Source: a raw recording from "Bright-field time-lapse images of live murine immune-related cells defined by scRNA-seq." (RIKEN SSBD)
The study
The depositors filmed single live mouse cells in bright field, then isolated each with an automated cell picker and profiled it by single-cell RNA sequencing, which gave its type. One set covers three cell lines (T cell, leukemia, hematopoietic progenitor); the other covers primary blood CD4+ T, CD8+ T and B cells.

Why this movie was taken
It is one of many recordings in a collection pairing a cell's label-free appearance over time with its sequencing-defined type; it was not chosen for any event. This cell was assigned to the hematopoietic progenitor line; the three lines were imaged as a mixture (inferred from the file name). Nikon Ti2-E inverted microscope, 20x objective, one focal plane, no fluorescent marker: grey level is optical contrast and depends on focus. 30 frames, 1 min apart, 0 to 29 min. The field is a 32 x 32 µm crop, enlarged 4x to 0.08 µm per pixel, with fixed contrast and no frames dropped or averaged. The crop appears re-centred on the cell (inferred), so travel cannot be measured. No treatment is recorded; medium, temperature and substrate are unknown.

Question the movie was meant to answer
What do the outline, size and internal texture of a cell of this type look like in bright field over about half an hour, and do they change?

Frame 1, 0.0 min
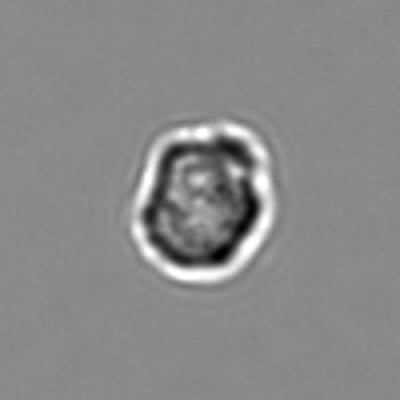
This is a single mouse hematopoietic progenitor-line cell, a non-adherent, dividing blood precursor. In such cells generally, a large nucleus fills most of the volume, leaving a thin layer of cytoplasm with mitochondria and vesicles. Beneath the membrane lies a cortex of actin and myosin II: its tension rounds the cell, while local actin assembly, or detachment of membrane from cortex, pushes out ruffles or blebs. With no label and no recorded treatment, the movie asks how far this cell reshapes its surface and rearranges its contents in half an hour. Its identity comes from later sequencing, not from its appearance.

The cell now looks intact and compact, about 11 µm long and 9 µm wide, with a sharply refracting, continuous margin and no sign of spreading or of a long extension. It is not a relaxed sphere, however: the outline is angular, and one shoulder bulges outward beside a small bright spot just inside the edge. That shoulder is probably a blunt protrusion or bleb, with the spot a vacuole or a membrane fold; one frame cannot decide. The mottled interior suggests organelles overlying the nucleus, but no nuclear border can be traced with confidence, and neither condensed chromosomes nor a cleavage furrow is evident. Later frames will show whether the corners are active.

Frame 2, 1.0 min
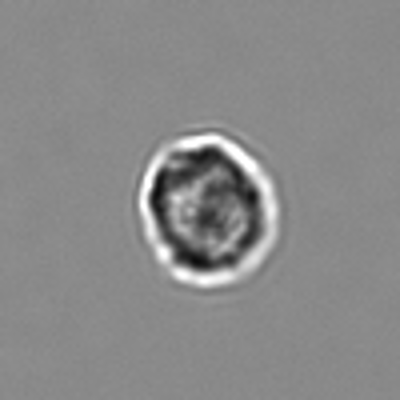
The cell has remodelled its surface within a minute: the bulging shoulder and the bright spot beside it are gone, leaving a smoother, more oval outline with a blunt corner at one end and a shallow indentation on the opposite flank. Its long axis shortened by a little under a micrometre and its outline covers about 9% less area, so it drew in as well as redistributing its shape. It probably became taller; the outline alone cannot show a loss of volume. The speed suits a short-lived protrusion. In other cells, blebs expand for 10–30 s and are drawn back over 1–2 min as actin reassembles under the bare membrane and myosin probably contracts it [PMC4632591], and ruffles can fold back as quickly. The lost spot was therefore more likely a fold or cleft at the base of the shoulder than a lasting vacuole, though this is a guess.

The interior pattern has also changed throughout, with a darker patch now near the centre. Organelle movement could contribute, but a loosely held cell may simply have rolled, carrying the shoulder out of profile. One-minute sampling cannot separate retraction from rotation.

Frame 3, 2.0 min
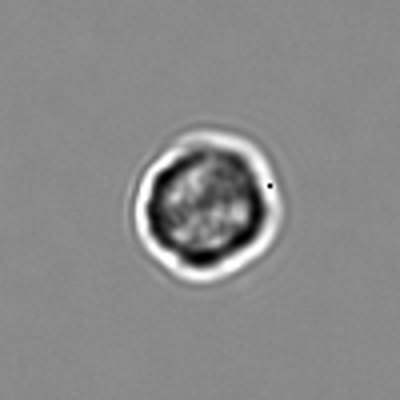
The cell has drawn itself toward a rounder form: the long axis shortened slightly as the short axis widened, and the indented flank filled out. That is what cortical tension tends to do to a loosely held cell, with actomyosin pulling in corners while internal pressure pushes out hollows. The surface is not at rest, though. A broad, low bulge now caps the end where the blunt corner was, meeting the neighbouring margin at a small step. It is probably a shallow bleb or broad ruffle, but nothing here shows whether membrane has left the cortex.

The dark zone beneath the margin is thicker and more continuous, and the interior mottling is coarser and rearranged. A rounder, taller cell would refract this way, but so would a small focus shift, so I would not read it as organelles moving. Rolling also remains possible. The sharp black dot on the rim is probably a camera artefact, not a granule.

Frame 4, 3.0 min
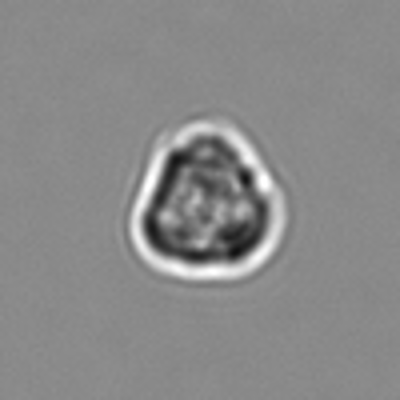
The cell has turned the shallow bulge into a distinct blunt lobe and lost its rounder form, so the earlier rounding was only a brief phase. The body tapers into this lobe, with one flank now nearly straight and the opposite end flatter and broader. The long axis grew by about 0.8 µm and the cell widened too, so its outline covers about 12% more area. A taller, rounder cell relaxing into a lower, broader one would do this without any gain in volume. Probably cortical contraction along the body drives cytoplasm into a weaker region of cortex, though local actin assembly could also push the lobe out.

The lobe is paler than the dark margin elsewhere, and a dark band crosses its base. In a bleb this could be cortex left behind, but a fold or the edge of the nucleus would look similar. Growth at the same end over two frames favours active protrusion over rolling alone. A bright notch has appeared on the other flank, probably a cleft between bulges. The black dot has gone, as expected of an artefact.

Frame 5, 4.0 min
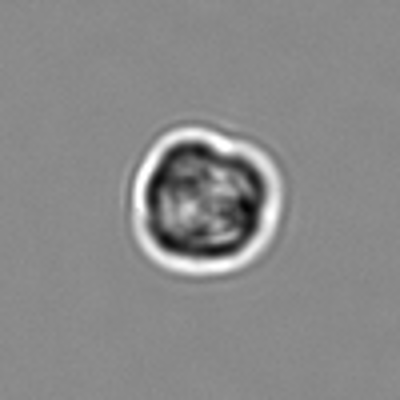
The cell has pulled its lobe most of the way back and is compact again: the long axis shortened by nearly a micrometre, and the straight flank beside the lobe became convex. The outline also covers about 7% less area, which need not mean lost volume, since a cell drawn in by cortical tension can become taller. The former lobe now has a dark margin like the rest of the cell. This would fit actin and myosin rebuilding beneath a bleb and retracting it, but a thicker, rounder edge would look the same.

The surface still has a cleft, now close to the top of the retracted end, with a broad, rounded shoulder beyond it. If this is the earlier notch, it moved about 40° around the margin. The interior mottling matches its earlier pattern best after a turn of similar size, so the cell probably rotated in its plane by 35–40° and carried the cleft along, although the match is only moderate. Rotation alone would not shorten the cell or narrow its outline, so the lobe was still retracted. No nucleus can be traced.

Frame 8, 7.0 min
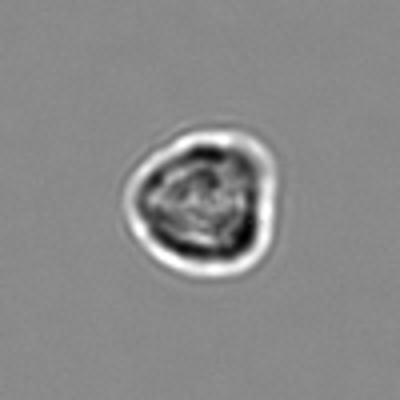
The cell keeps deforming its surface without settling on a lasting front. Within a minute it smoothed away the cleft between its two shoulders, as expected of a shallow gap between transient bulges, and tapered toward one blunt end. It then became a rounded triangle, and by now has a nearly flat flank between two corners, with a third opposite. Overall size changes little, so the cell is mostly redistributing its volume. Uneven cortical tension, with weaker regions bulging while neighbouring ones contract, would produce this, though local actin assembly could also push out corners.

Two corners had a paler margin a minute ago, and one does now, recalling the earlier lobe; these are probably thin or freshly extended regions, but tilt or focus could lighten them too. Rotation accompanies the reshaping. As the taper became a triangle, the interior mottling turned by about 30° largely intact while the outline did not turn with it, so the cell both rotated and moved its corners. Turning by roughly 50° would nearly align the last two triangular outlines, so rotation may explain much of that step. Curved bands now run through the interior, yet none persists clearly enough to be called a nuclear border.

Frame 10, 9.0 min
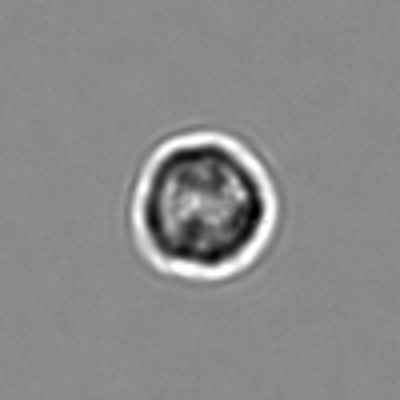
The cell went through another bulge-and-round cycle. Within a minute it pushed out a broad, flat-topped lobe with a paler margin, set off by an indented flank and a dark band across its base, much like the lobe at 3 min. A minute later the cell is nearly round with a continuous dark margin. Its length hardly changed. Instead, the indented flank filled out and the broad base narrowed, so the lobe merged into the body rather than simply being pulled back. Cortical tension evening out around the cell would do this, probably as actin and myosin rebuilt beneath the lobe.

This time several interior features are recognisable across the rounding: a dark zone toward the lobe end, a paler centre and a dark patch opposite. That weakens large-scale rolling as the explanation for this step, though focus still affects the texture. A low, pale bulge ending in a small step now sits on the margin roughly opposite the former lobe, perhaps a new shallow bleb.

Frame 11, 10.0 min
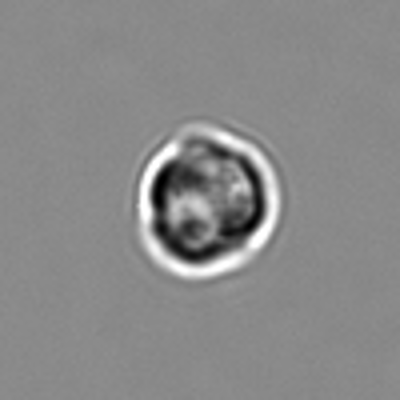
The cell has broken its near-round phase within a minute by bulging at both ends, so the even cortical tension I inferred at 9 min was brief. A small cap with a pale, weakly refracting margin now projects close to where the last lobe had merged, meeting the neighbouring edge at a sharp step. At the opposite end, the low bulge has lost its step and probably broadened into a rounded lobe, marked off by shallow indentations on both flanks. The cell lengthened by somewhat under a micrometre and narrowed slightly, as expected if a contracting middle squeezed cytoplasm toward weaker cortex at the ends.

The abrupt, pale cap looks most like a fresh bleb, though a thin ruffle is possible. The granular patch along one flank and the two dark zones remain recognisable, arguing against wholesale rolling. One dark zone is now a compact spot within a paler ring in the broad lobe, perhaps a vacuole or organelle cluster, or a focus effect.

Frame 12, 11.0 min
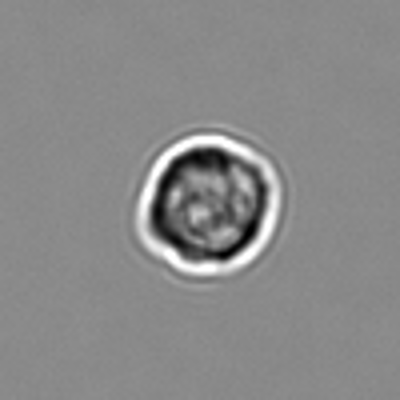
The cell has taken back both end bulges and is compact again. The pale cap is gone and its end now has a smooth, thick dark margin, so the cap existed for less than two minutes. That suits a small bleb reclaimed as actin and myosin rebuild beneath its membrane, although a ruffle folding back could be as quick. The cell shortened by about a micrometre without clearly widening, so its outline covers less area; it probably became taller rather than losing volume.

Tension is still uneven around the cortex: where the broad lobe was, a narrower, low bulge now ends in a sharp step, and a shallow dent sets off a blunt corner near the opposite end. The bulge could be a lobe remnant or a new bleb.

The dark spot in its pale ring has given way to a bright patch bounded by curved bands, which weakens the vacuole reading. The interior is too rearranged to exclude rolling or a focus shift this time.

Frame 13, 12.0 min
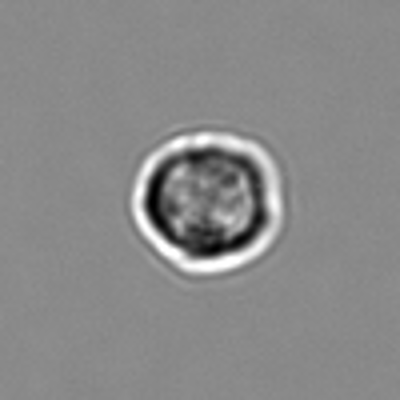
The cell is smoothing its larger irregularities while tension remains uneven around its cortex. Within a minute, the low bulge lost its sharp step, its neighbouring flank straightened, and its pale base gained a thick dark margin. Pale bulges have now darkened several times as they were absorbed, which fits actin and myosin rebuilding beneath a bleb, though a thicker edge would look the same. The dent beside the blunt corner near the opposite end also filled out. Overall size barely changed and the cell is slightly wider, so it mainly redistributed its shape.

A slight angle now interrupts one side, just beyond a shallow flattening, perhaps the next weak region.

The curved bands and bright patch have given way to a roughly round, finely mottled area with a dark patch near the former bulge. It could overlie the nucleus, but the dark rim alone could frame it. The bulge's remnant kept its place, which argues against large in-plane turning; tilt or focus could still rearrange the texture.

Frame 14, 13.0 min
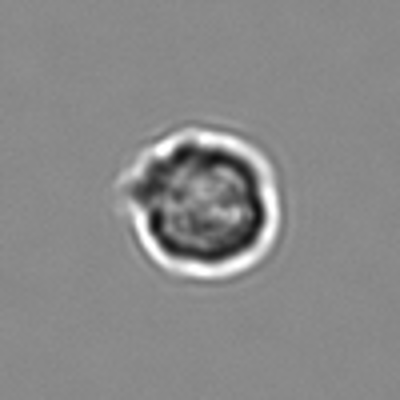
The cell has pushed out a new kind of protrusion within a minute: a ragged, pointed projection reaching about 1.3 µm beyond a flank that was smooth and darkly margined at 12 min. Unlike the earlier rounded bulges, it tapers to a faint tip and interrupts the sharp margin, while the dark edge running from its base to a neighbouring corner is broken and scalloped. A thin ruffle driven by branched actin assembly would refract weakly and look irregular like this, whereas pressure in a bleb tends to make a smooth dome. A collapsing bleb or debris touching the membrane remains possible. The rest of the margin keeps its strong contrast, so nothing suggests that the cell has ruptured.

Elsewhere the body stays nearly round but broadens by about half a micrometre, its outline covering some 7% more area, and the last bulge's corner is smoothed away. The cell may be settling slightly flatter. The slight angle I suspected as the next weak region did not bulge. A bright interior patch roughly kept its place, but the rest of the mottling no longer matches, so rolling cannot be excluded as part of the change.

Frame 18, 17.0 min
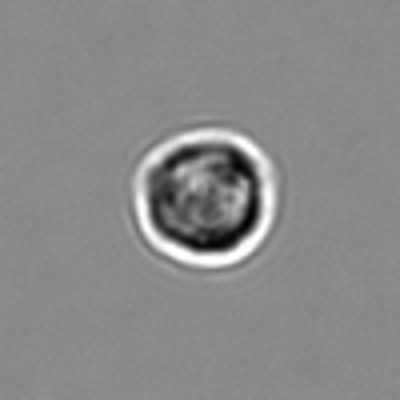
The cell passed through another burst of surface activity and then rounded up, reaching its most nearly circular outline in several minutes. The ragged projection lasted less than two minutes: by 14 min a smooth, dark-margined lobe occupied that flank, set off by a dent, while shallower bulges roughened the opposite side. Such a quick replacement suits a ruffle folding back or a bleb being reclaimed; debris fits less well, though it could have drifted off.

At 15 min a pale blunt corner again stood out on the projection's flank while the body narrowed slightly, so the cell redistributed its shape rather than lengthening. Over the next two minutes it shortened by about 1 µm and passed through a flat-sided form before rounding. Its outline now covers about 11% less area than at 15 min, the smallest so far, so rising, more even cortical tension probably made it taller, without necessarily losing volume.

A short stretch of margin on that same flank remains paler, perhaps locally weaker cortex, though rotation makes this uncertain. Curved bands fill the interior, but still define no nuclear border.

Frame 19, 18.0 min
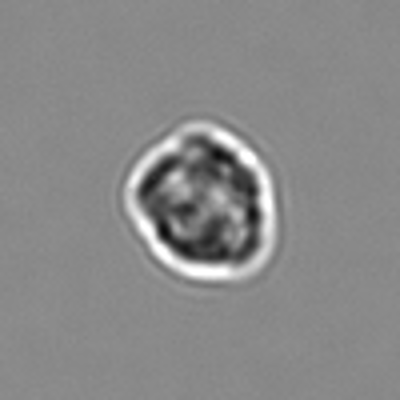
The cell has abandoned its round phase within a minute, bulging at several places at once, so the even cortical tension I inferred at 17 min was brief. It lengthened by roughly 1.5 to 2 µm without clearly narrowing, and its outline now covers more area. This mirrors the earlier contraction and fits a cell that grew taller as it rounded and is now relaxing flatter, with no need for swelling. The thinner, broken dark margin agrees with a lower edge, though focus could contribute.

The most distinct bulge is a small, blunt lobe with a weakly refracting margin and a step on one side of its base, resembling the earlier probable blebs. A broader, pale corner lies roughly opposite, and a third corner projects from one side. The lobe did not arise clearly from the pale stretch I suspected as weak cortex, although rotation could hide a match. The interior pattern has broken into coarse patches, so rolling cannot be excluded, but turning a near-sphere would not make these corners.

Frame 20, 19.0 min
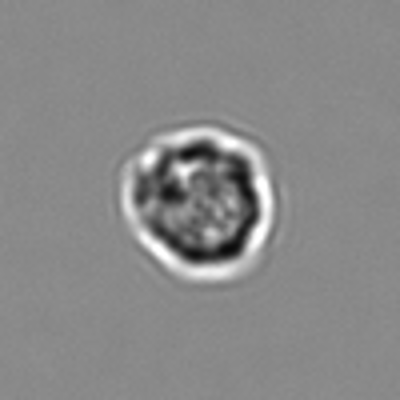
The cell has shortened again while redirecting its bulging to one side. It took back the small lobe and the pale corner roughly opposite within a minute, shortening by just under 1 µm along that axis. A thick dark margin now lines both sites, as after earlier bulges, fitting rebuilt actin and myosin beneath them. The outline covers almost the same area as before, so cytoplasm was moved elsewhere rather than the whole cell drawing in.

Meanwhile the third corner has become a broad, pale-margined lobe, marked off by a sharp bright cleft, with a dark band and patch running inward along its base. Cortex contracting elsewhere probably pushed cytoplasm into this weaker region, making a bleb; a broad ruffle remains possible. The cleft resembles the bright spot beside the shoulder at 0 min and supports reading that spot as a fold at a lobe's base. A second bright wedge lies deeper, perhaps a continuation of the fold or a vacuole.

The rest of the interior is now finely granular, partly perhaps through focus, still without a traceable nuclear border. The lobe's growth at an existing corner argues against rotation alone.

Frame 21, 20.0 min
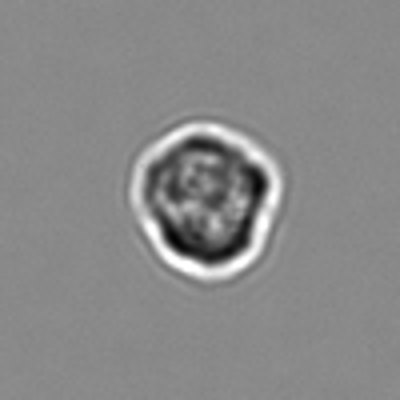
The cell has absorbed its one-sided lobe within a minute and shifted the bulging to the opposite flank. The sharp cleft vanished and the outline now runs smoothly over that site, leaving a blunt corner with a continuous but still moderately dark margin, so the lobe was probably merged into the body as tension evened out locally. The deeper bright wedge disappeared with the cleft, which favours a continuation of the fold over a lasting vacuole.

Across the cell, a rounded shoulder now projects above a slightly hollowed flank. Overall size is about the same, so cytoplasm was mostly redistributed. Unlike most earlier bulges, this shoulder has a thick dark margin already, so a pale edge is not a dependable sign of fresh protrusion; the shoulder may instead be thicker, or its cortex may have rebuilt between frames.

A bright patch near the narrower end roughly kept its place, arguing against large in-plane turning, but the remaining texture changed too much to exclude tilt or focus.

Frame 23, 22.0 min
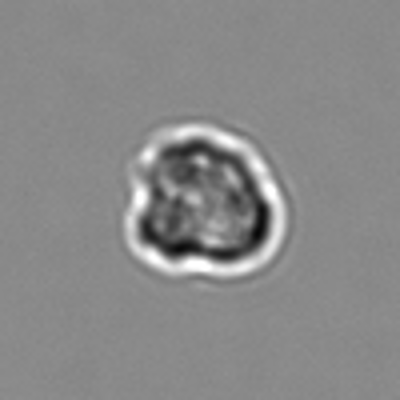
The cell pushed out and largely took back another pointed projection, then recast its outline into several rounded lobes. At 21 min the projection reached roughly 1 µm from the blunt corner left by the last lobe, while the opposite shoulder became more distinct. That corner's cortex had probably not fully recovered, so my inference at 20 min that tension had evened out there looks premature. The tapered, weakly refracting tip resembles the 13 min projection and suits a thin ruffle; a pale line across its base could be a fold or cortex left beneath a bleb.

By 22 min only a faint, broken stretch of margin marks the site, beside an indentation. The formerly narrow end is broad and cleft between two dark-margined lobes, probably through uneven contraction. In-plane turning may contribute, but the pale site shifted less than the corners, so rotation alone does not fit. The one-sided cleft, without visible condensed chromosomes, gives little reason to suspect cytokinesis.

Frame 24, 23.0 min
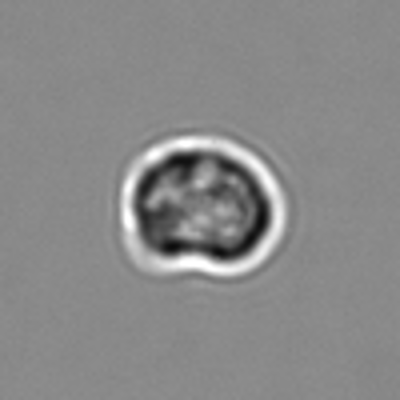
The cell has repaired its most irregular flank within a minute and settled into a smoother, bean-like form. The indentation and faint, broken margin left by the last projection are gone. A convex edge with a thick dark margin replaces them, the recovery seen after earlier protrusions, probably as rebuilt actin and myosin restored local tension. The cleft between the two lobes stayed in place, which argues against large in-plane turning having hidden the ragged site. The cell narrowed by somewhat under a micrometre across the cleft while lengthening slightly, so it mostly redistributed its volume.

The cleft is now a broad, smooth hollow, with no matching furrow opposite, so cytokinesis remains unlikely. Tension is still uneven: the lobe between the hollow and the repaired flank has lost part of its dark margin and refracts weakly at its outer edge. That lobe is probably thinning or starting to bulge, although tilt could soften it too. The interior texture has rearranged again, without a traceable nuclear border.

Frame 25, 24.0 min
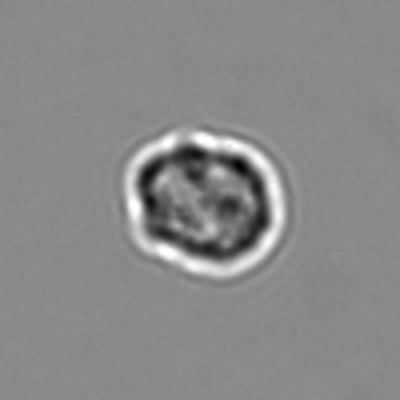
The cell drew in the lobe that I suspected at 23 min was starting to bulge and pushed out a small bulge on the roughly opposite flank instead. The pale lobe shortened and regained much of its dark margin, so its weak edge is better read as a retracting or tilted lobe than as the start of growth. The neighbouring hollow mostly filled out, leaving a shallow, slanting dent. Overall size barely changed, so the cell mainly redistributed its volume, probably as cortical tension shifted around the surface.

The new bulge is low and blunt, with small steps at its base and a weakly refracting tip, on a flank that was smooth a minute ago. It could be a small bleb or a thin ruffle.

The long axis turned only slightly, so a large in-plane rotation is unlikely. Beneath the bulge, a bright patch beside a dark one may persist, slightly displaced, but the rest of the mottling no longer matches, so rolling out of the plane cannot be excluded. A compact dark spot has appeared deeper inside, perhaps an organelle cluster, a vacuole or a focus effect.

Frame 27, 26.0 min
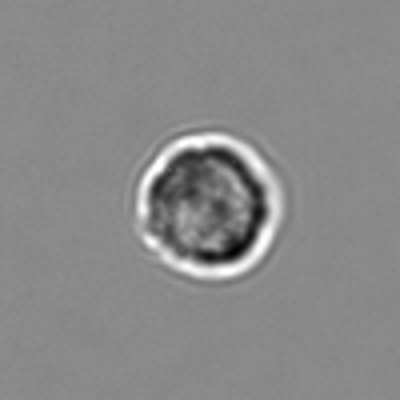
The cell has been through another bulge-and-round cycle, ending close to a circle with one weak spot on its surface. By 25 min it had taken back the small bulge, leaving a cleft between two dark-margined shoulders near that site, while the slanting dent on the opposite flank filled out. Within the next minute it shortened by a little over 1 µm across its long axis without widening, its outline covering about 11% less area, and only a slight nick in the margin remains near the cleft. As at 17 min, stronger and more even cortical tension probably drew it taller, with no need for volume loss.

Rounding is incomplete. A small, pale corner with a sharp step has appeared near where the pale lobe retracted, with a faint dark band across its base and a thin, broken dark margin beside it. It could be a new bleb or ruffle from locally weak cortex, though tilt could also thin the margin. The deeper dark spot is now only diffuse, which favours focus or shifting organelles over a stable vacuole.

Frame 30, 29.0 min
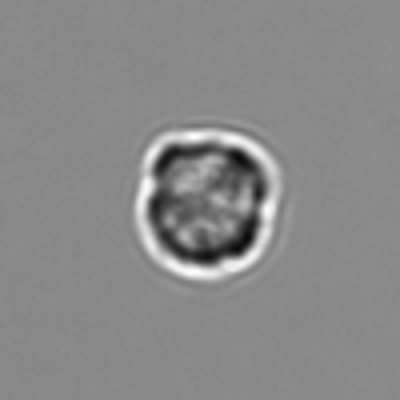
The cell took back the pale corner seen at 26 min, then broke its rounding again. By 27 min it was still nearly circular and a smooth edge with a thick, dark margin replaced the corner, so this was probably another small bleb or ruffle reclaimed by rebuilt actin and myosin. A minute later the cell tapered toward a blunt, dark-margined corner on the same side and narrowed, and by now it has redistributed that taper into several low, rounded shoulders separated by shallow dents. In this last minute it broadened and its outline grew by about 10% in area, which fits a cell relaxing flatter as uneven cortical tension moves cytoplasm around.

Two dents now lie on roughly opposite flanks, but they appeared within a minute alongside others, without marked elongation or visible condensed chromosomes, so they are weak evidence for cytokinesis; the recording ends before they could be followed. The coarser interior still shows no traceable nuclear border, and rolling or focus may contribute.

Over 29 minutes the cell repeatedly bulged and rounded with little lasting size change and no sustained front. That shows a restless surface, but cannot identify its molecular cause.

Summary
This hematopoietic progenitor-line cell behaved as a loosely held, rounded cell whose surface never stayed at rest. In cells generally, an actin–myosin cortex under tension rounds the body, while weak cortex lets blebs bulge and local actin assembly pushes out ruffles. Here the cell swung between rounding and bulging. A shoulder present at 0 min was gone by 1 min, blunt lobes formed at 3 and 8 min, and each merged or was pulled back within about a minute. Small bulges capped both ends at 10 min and were reclaimed by 11 min. Thin, pointed projections about 1 µm long appeared at 13 and 21 min and were lost or nearly lost by the next frame. The cell was most nearly round at 9, 11–12, 16–17 and 26–27 min, and each time bulged again within a minute or two. It also turned: the interior pattern rotated by about 30° between 5 and 6 min, and probably by a similar angle between 3 and 4 min. By 29 min it had several low shoulders. It stayed about 9–11 µm across, formed no sustained front and did not divide. Uneven, shifting cortical tension probably explains most of this, but neither tension nor any molecule was measured.

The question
The movie answers partly. Outline is answered best for this cell: it is compact and sharply bounded, and it changes form within a minute, from angular (0 min) to triangular (7 min), ragged on one flank (13 min), shouldered (20 min) and many-shouldered (29 min). Size is fairly clear: width stays near 9–11 µm, and the outline's area ranges from about 65 to 79 µm², changing by about 5% per minute on average and up to 16% (17–18 min), with no lasting trend. Volume cannot be judged from one focal plane. Texture is answered poorly: the mottling can be followed across only a few one-minute steps, no nuclear border can be traced, and organelle movement cannot be separated from rolling or focus. Three other recordings of the same line show similarly compact cells of similar roundness, with small changing lobes, but larger on average (10.5–13 µm against 9.7 µm equivalent diameter). One leukemia-line cell was strongly elongated, and one T-line cell carried broader protrusions. That suggests compactness may be typical of this line and size is not fixed, but so few cells cannot establish it.

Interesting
1. Two kinds of protrusion may coexist: smooth, blunt lobes (3, 8, 10 min) and ragged, tapered projections (13, 21 min). They could be pressure-driven blebs and actin-driven ruffles. The lifetimes fit blebs, which in other cells expand for 10–30 s and retract over 1–2 min [PMC4632591], but one-minute sampling does not exclude ruffles. I have low to moderate confidence. Imaging membrane and F-actin every few seconds, with myosin II or Arp2/3 inhibited, would test this.

2. Pale bulges often gained a dark margin as they were absorbed (3–4, 8–9, 11–12 min), which could mark cortex rebuilding. However, pale margin was about as common on flat stretches as on bulges, those stretches usually darkened within a minute too, and the shoulder at 20 min was dark when first seen. A pale edge is therefore a poor marker of bare membrane, and confidence is low. A myosin II or ezrin reporter with focal stacks would tell.

3. The rounder the cell was, the less area its outline covered and the stronger its edge contrast. Two of the three other cells of this line clearly showed the same link between roundness and area. Probably cortical tension draws a rounding cell taller and it relaxes flatter as it bulges, though a focus shift could change apparent area and contrast together. Rounding recurred without a detectable regular rhythm in these 30 frames. Confidence is moderate for the link and low for its cause. Focal stacks or volume imaging with a RhoA activity reporter would test it.

